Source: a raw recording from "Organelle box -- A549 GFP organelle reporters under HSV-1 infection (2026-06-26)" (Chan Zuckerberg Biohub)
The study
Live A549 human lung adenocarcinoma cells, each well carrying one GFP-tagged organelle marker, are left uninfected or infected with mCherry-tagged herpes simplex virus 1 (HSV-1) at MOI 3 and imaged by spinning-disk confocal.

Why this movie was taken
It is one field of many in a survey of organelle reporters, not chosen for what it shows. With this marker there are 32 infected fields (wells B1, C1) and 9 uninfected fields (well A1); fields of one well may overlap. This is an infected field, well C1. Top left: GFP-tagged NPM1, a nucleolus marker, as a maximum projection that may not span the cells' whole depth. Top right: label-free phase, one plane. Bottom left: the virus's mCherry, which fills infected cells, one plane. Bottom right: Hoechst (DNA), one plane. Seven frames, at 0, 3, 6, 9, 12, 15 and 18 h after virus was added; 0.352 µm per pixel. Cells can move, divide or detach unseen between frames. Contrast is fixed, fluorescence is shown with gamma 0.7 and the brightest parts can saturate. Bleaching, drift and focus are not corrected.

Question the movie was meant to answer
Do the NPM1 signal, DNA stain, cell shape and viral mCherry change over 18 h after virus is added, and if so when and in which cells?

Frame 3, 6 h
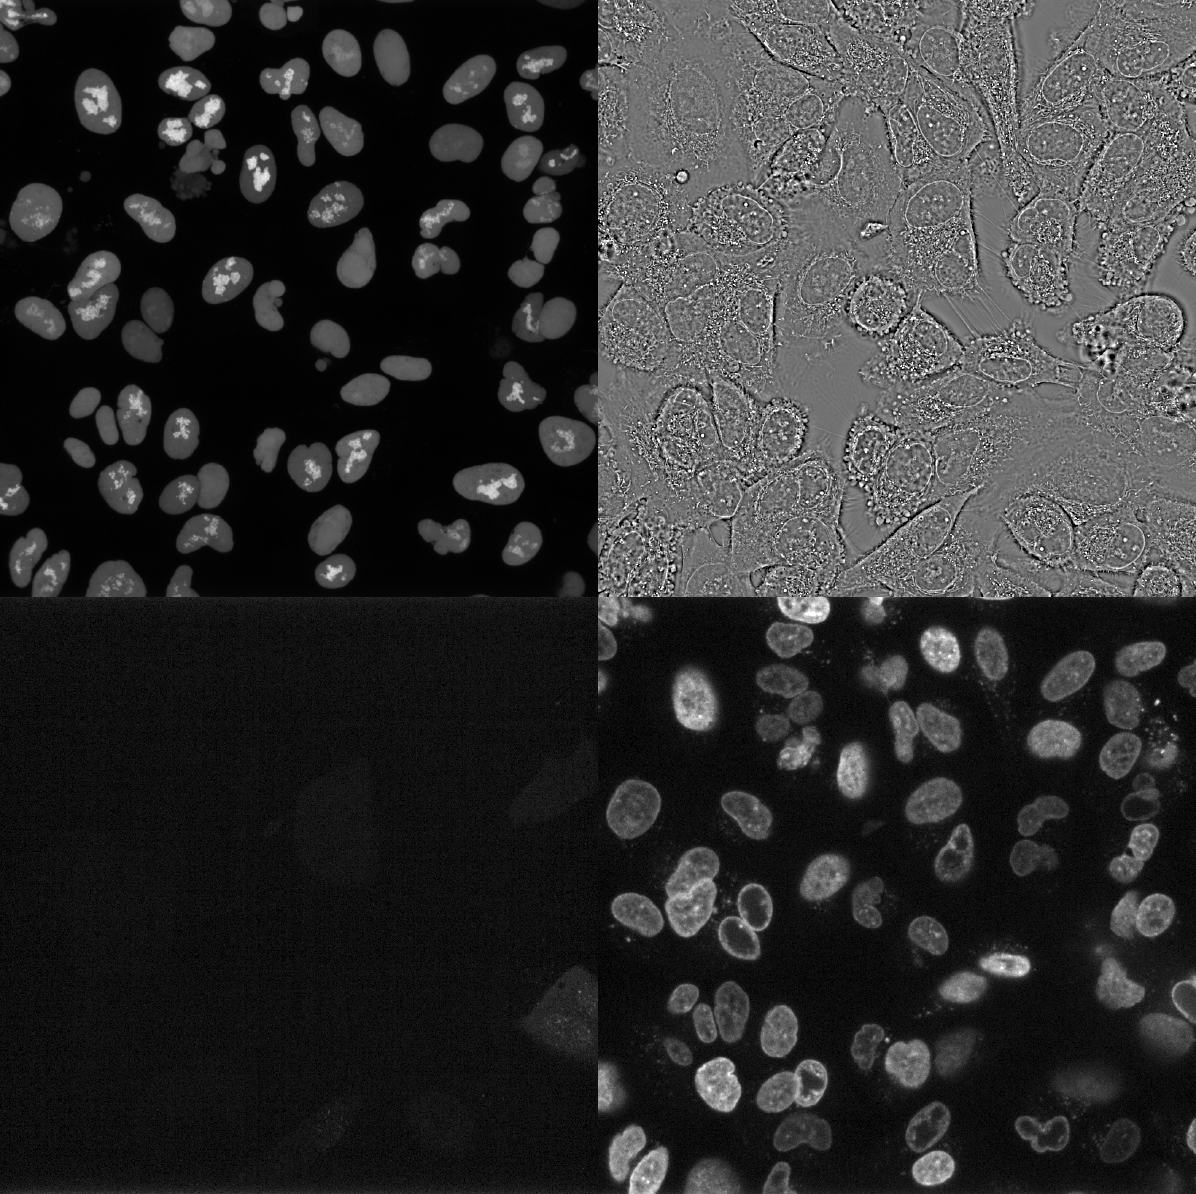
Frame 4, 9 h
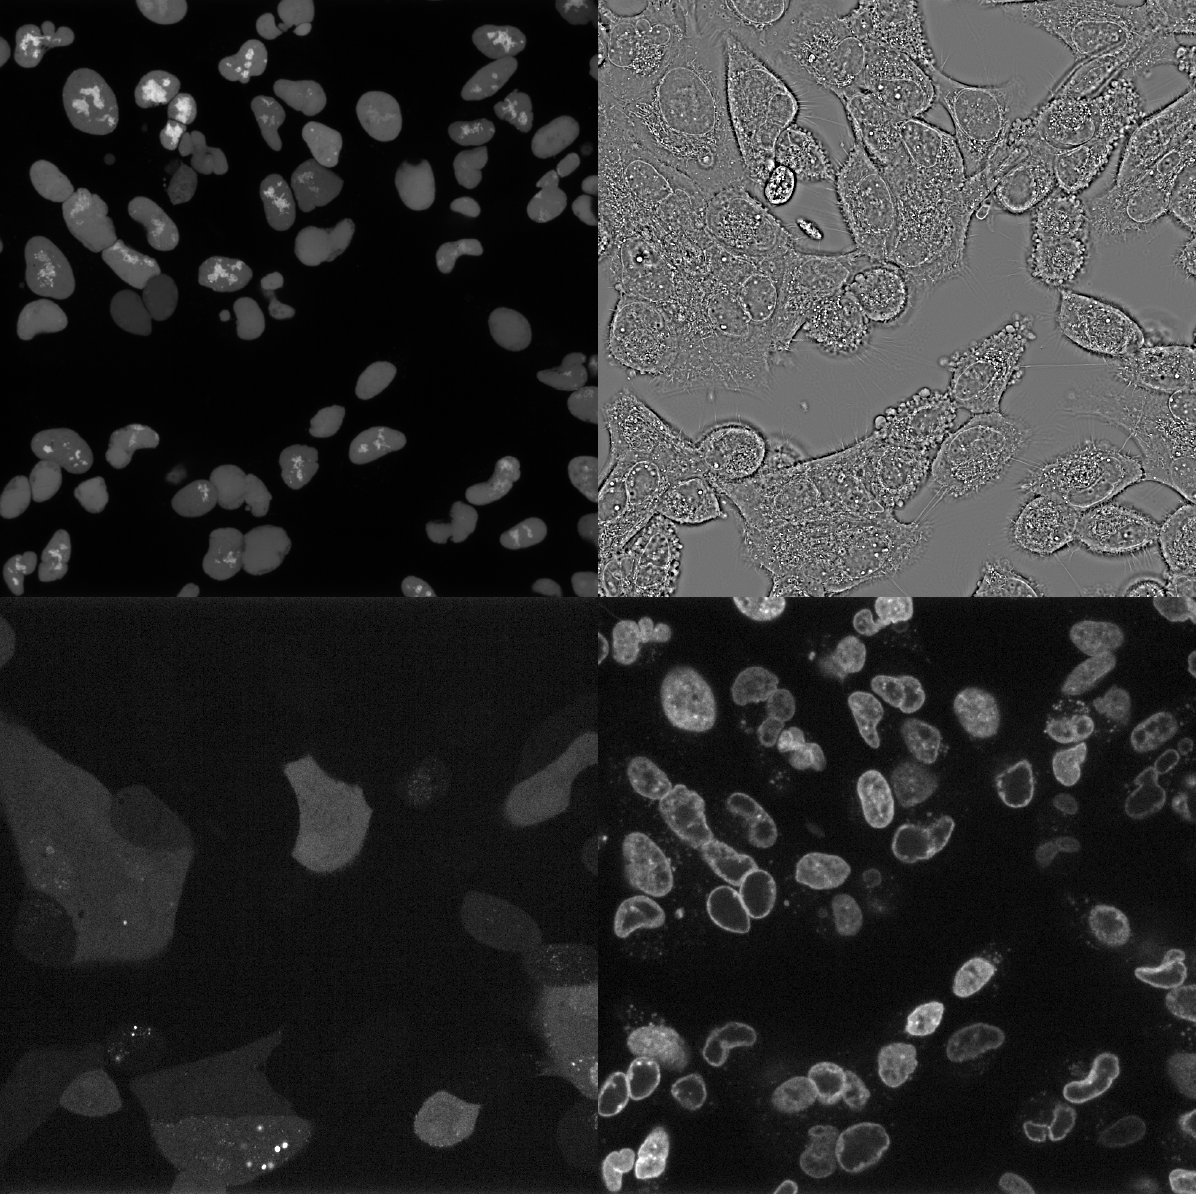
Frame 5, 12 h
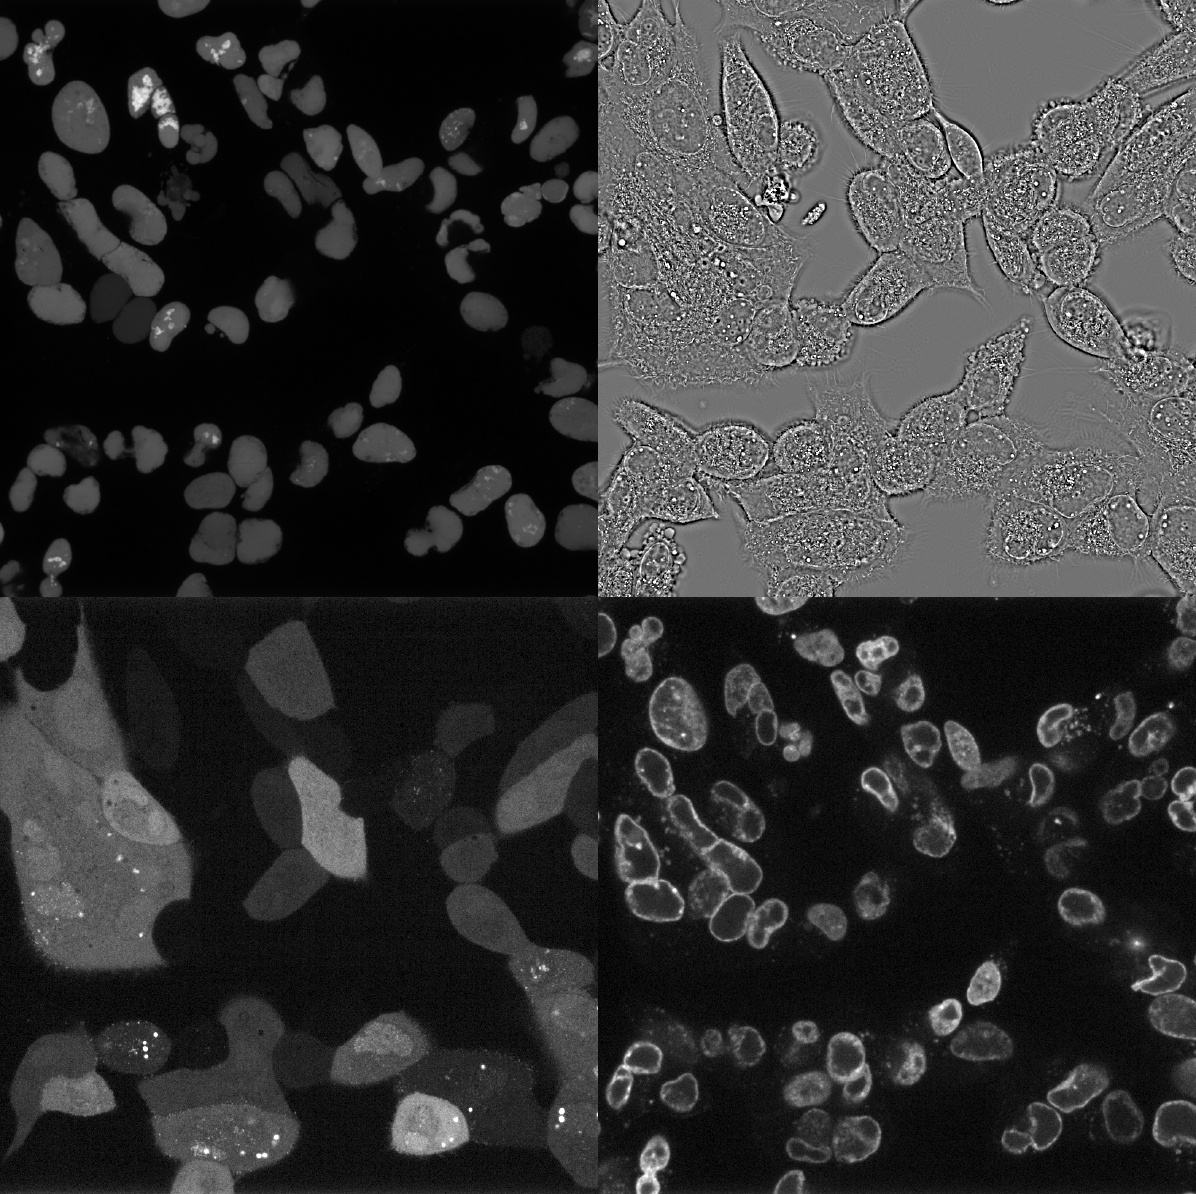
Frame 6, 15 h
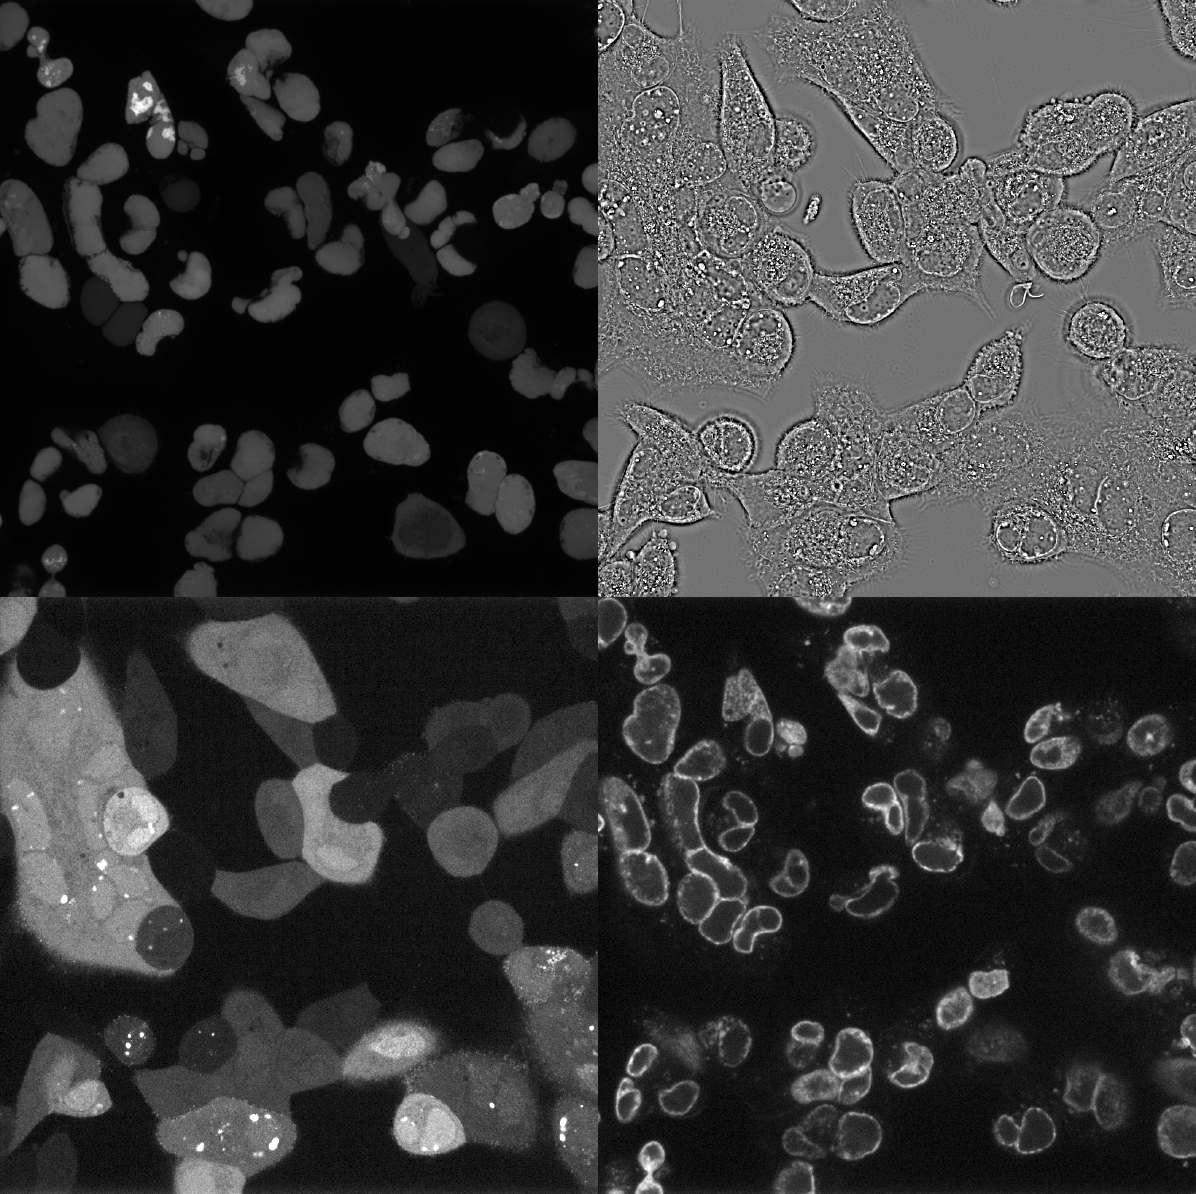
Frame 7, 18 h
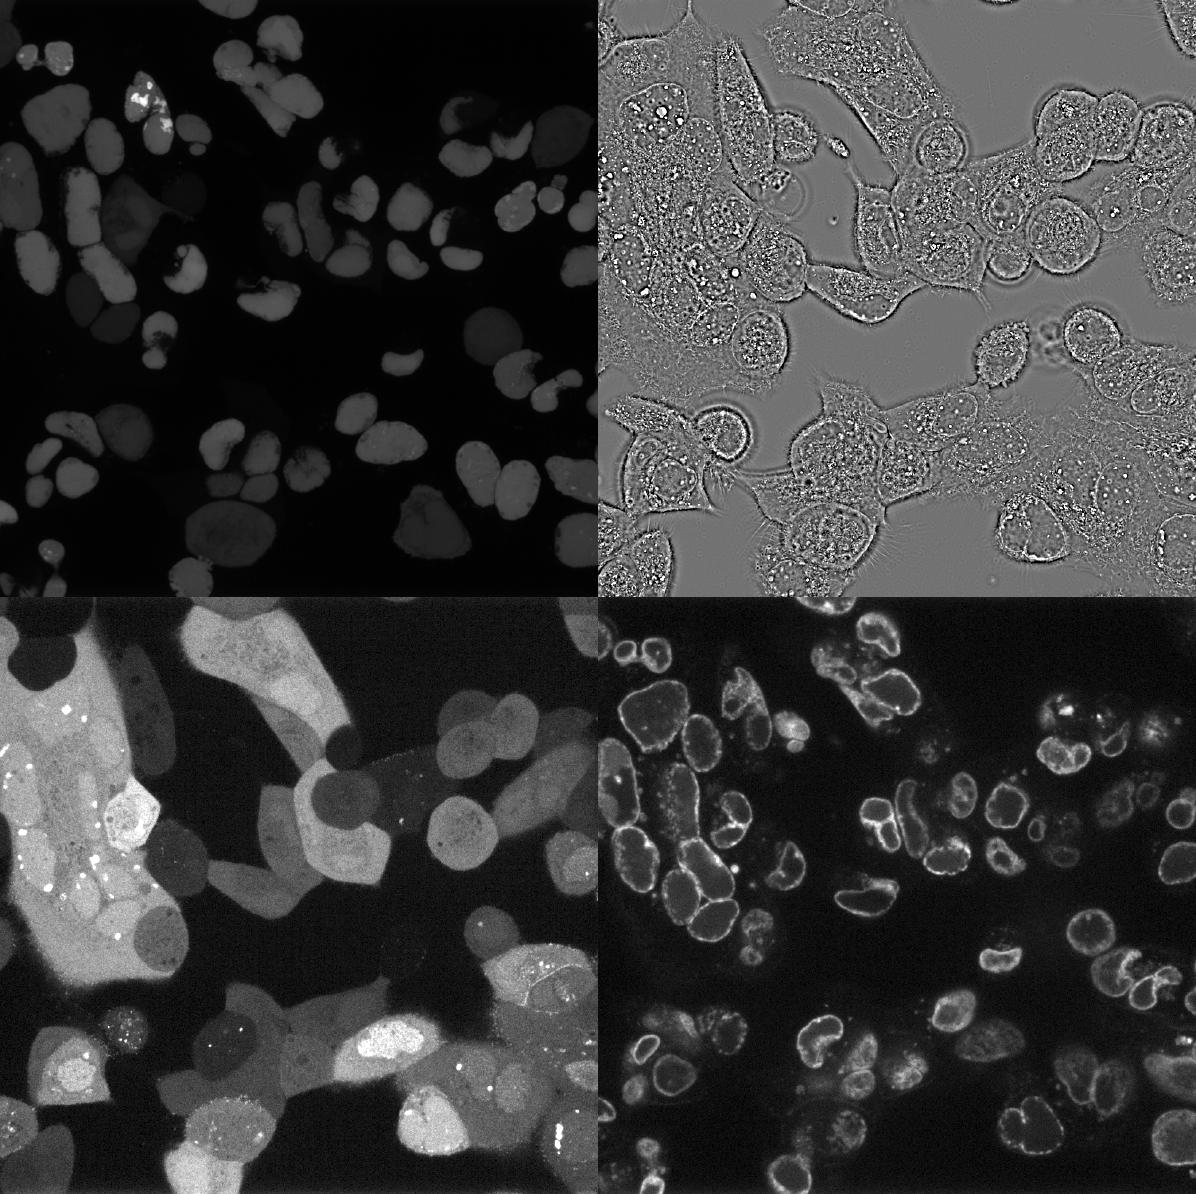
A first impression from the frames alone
NPM1 leaves the nucleus and fills the whole cell while Hoechst still marks a nucleus. Frames: in the edge cell NPM1 is confined to a kidney-shaped nucleus at 15 h and is dim and cell-wide at 18 h. The oval cell changes similarly, and other cells show the spread at 15 h. It occurs in bright and weak mCherry cells, so reporter level does not predict it. Inference: the nuclear envelope may rupture, import may fail, or the cell may be dying. HSV-1 is known to disrupt the lamina for capsid egress, but large-scale mixing of a nuclear protein would be a stronger barrier failure.

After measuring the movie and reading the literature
NPM1 spreads through some herpes-infected cells
In 14 tracked cells from four herpes-infected fields, NPM1, a protein normally kept in the nucleus, filled the whole cell between one 3-hour frame and the next while DNA stain still marked a nucleus; why it leaves is untested.

First, what is missing: no death dye, inert nuclear cargo, lamin or BAF reporter, z-stack or minute-scale imaging was available. The cause of this event is untested.

What is seen is clear. NPM1 normally sits in the nucleolus and nucleus. In this infected field it fills the nucleus in one frame and the whole cell in the next, while neighbours stay sharply nuclear. The edge cell, oval cell and rounded weak-mCherry cells all do this. I tracked 14 such cells in four infected fields, chosen because they spread. The nuclear/cytoplasmic ratio fell in 14 of 14, from 26 or more to 0.66-2.44. Hoechst showed a clear rim in 11 of 14; oval and roundL are patchy and R2 is blurred, so those three are weaker. Nuclear mCherry rose in 12 of 14 and slipped about 4% in two, which argues against lysis first. Six followed cells all stayed cell-wide by eye.

Spread occurs in 3 of 3 other infected movies. Two uninfected movies also contain cell-wide GFP. One such cell was verified as metaphase; the rest mostly look like dividing pairs, and one is unclassified.

Several measurements limit the reading. Ratios shift by up to about 0.5 with the mask. In 4 of 4 followed cells with usable masks the ratio later rose somewhat. GFP sums fell in 11 of 14. Area-based measures do not separate infected from uninfected fields before 18 h. Reporter level was not compared with non-spread cells.

On mechanism, NPM1 was clearly lower in the nucleus than the cytoplasm in 4 of 14 cells, three with good masks, where mCherry was nuclear-high. This hints at import failure or cytoplasmic binding, but 7 of 14 stayed above 1. One polykaryon filled gradually, another was partial, and the main-field syncytium did not spread. A permeable barrier, transport or binding failure, and a dying sealed cell all remain open.

Could the projection make it? Not the spread: the signal covers cytoplasm away from any nucleus and follows the cell outline. It can distort the sums, the ratios and the apparent inversion, and a nucleus leaving the imaged depth in a rounding cell would look dimmer. The excerpt of 3 h frames hides speed.

The nearest opened paper shows HSV-1 pore and envelope impairment by electron and super-resolution microscopy; UL24-driven B23 redistribution is also known. What is left as new is the live view of NPM1 going cell-wide in some infected cells: a new case of a known kind.

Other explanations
Mitosis, 5%: the checked uninfected metaphase has a compact Hoechst plate, unlike the rim in 11 of 14 spread cells; not excluded for R2, and weaker for oval and roundL.
Lysis before spread, 5%: nuclear mCherry rose in 12 of 14. Of 6 followed cells mCherry total held or rose from first to last frame in 5, and fell 21% in B17tall. No death dye, so membrane integrity is inferred.
Dying but sealed cell, 20%: not excluded. Several spread cells are rounded, others flat; cell-wide or debris-like GFP cells exist at 0 h.
UL24- or US11-linked NPM1-specific relocalisation: inside the 30% import/binding share. NPM1 is one shuttling protein, so nothing here shows that nuclear proteins in general escape.
Blur, projection overlap or gamma, under 3% for the spread itself: signal fills the outline of the same cell in mCherry and phase, far from the nucleus, while neighbours stay sharp.
Fusion with an NPM1-poor cell, part of 'other': could dilute the polykaryons; not tracked.

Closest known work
Nearest opened: PMC6584977 (passages read), HSV-1 impairs nuclear pores and envelope; electron and super-resolution microscopy, nuclear material with capsids protruding into cytoplasm. Same: late nuclear barrier damage. Left as new: following live cells in which NPM1 goes cell-wide. That barrier damage causes it is untested.
PMC3019417 (passages read): HSV-1 UL24 redistributes B23/NPM1. Same protein; passages read do not describe cell-wide spread.
PMC10535440 (passages read): cites UL24-driven B23 dispersal; UL24 shuttles.
PMC4704560 (passages read): NPM1 shuttles and binds US11; a possible cytoplasmic anchor.
PMC6107581 (passages read): ESCRT-III and inner nuclear membrane in HSV-1 infection; not leakage.
PMC4962089 (abstract only in search): nuclear ruptures in lamin A/C-deficient cells tracked with a shuttling fluorescent protein; no virus.

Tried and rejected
- Area of intermediate GFP. At 18 h infected 0.058-0.138 of the frame against 0.005 and 0.007 uninfected, but earlier it fails to separate them: uninfected A_1_7 reaches 0.042 at 12 h, above all four infected fields at 12 h (0.011-0.032). It counts mitoses, dim nuclei and debris.
- Share of mCherry-positive non-bright-nuclear area with GFP >15 grey at 9/12/15/18 h: main 0.131/0.089/0.173/0.271; C_1_7 0.242/0.104/0.186/0.379; B_1_7 0.002/0.266/0.258/0.442; B_1_11 0.042/0.049/0.073/0.216. Highest at 18 h in 4 of 4, but not monotonic in 3 of 4, and 9 h values may include dim nuclei.
- mCherry nuclear/cytoplasmic ratio before vs after: lower after in 13 of 14, but the 'before' ring used the later cell outline and can include background; unusable as a barrier test.
- GFP sum as conservation: a maximum projection does not measure total protein, and 4 of 14 fell by a quarter or more.
- Bright-nucleus counts as denominator: lobed and touching nuclei.
- 'Sudden' and 'whole-cell collapse in all shared nuclei': dropped; one gradual polykaryon, one partial, one unaffected syncytium.
- Searches: no direct match among openly licensed titles and abstracts.

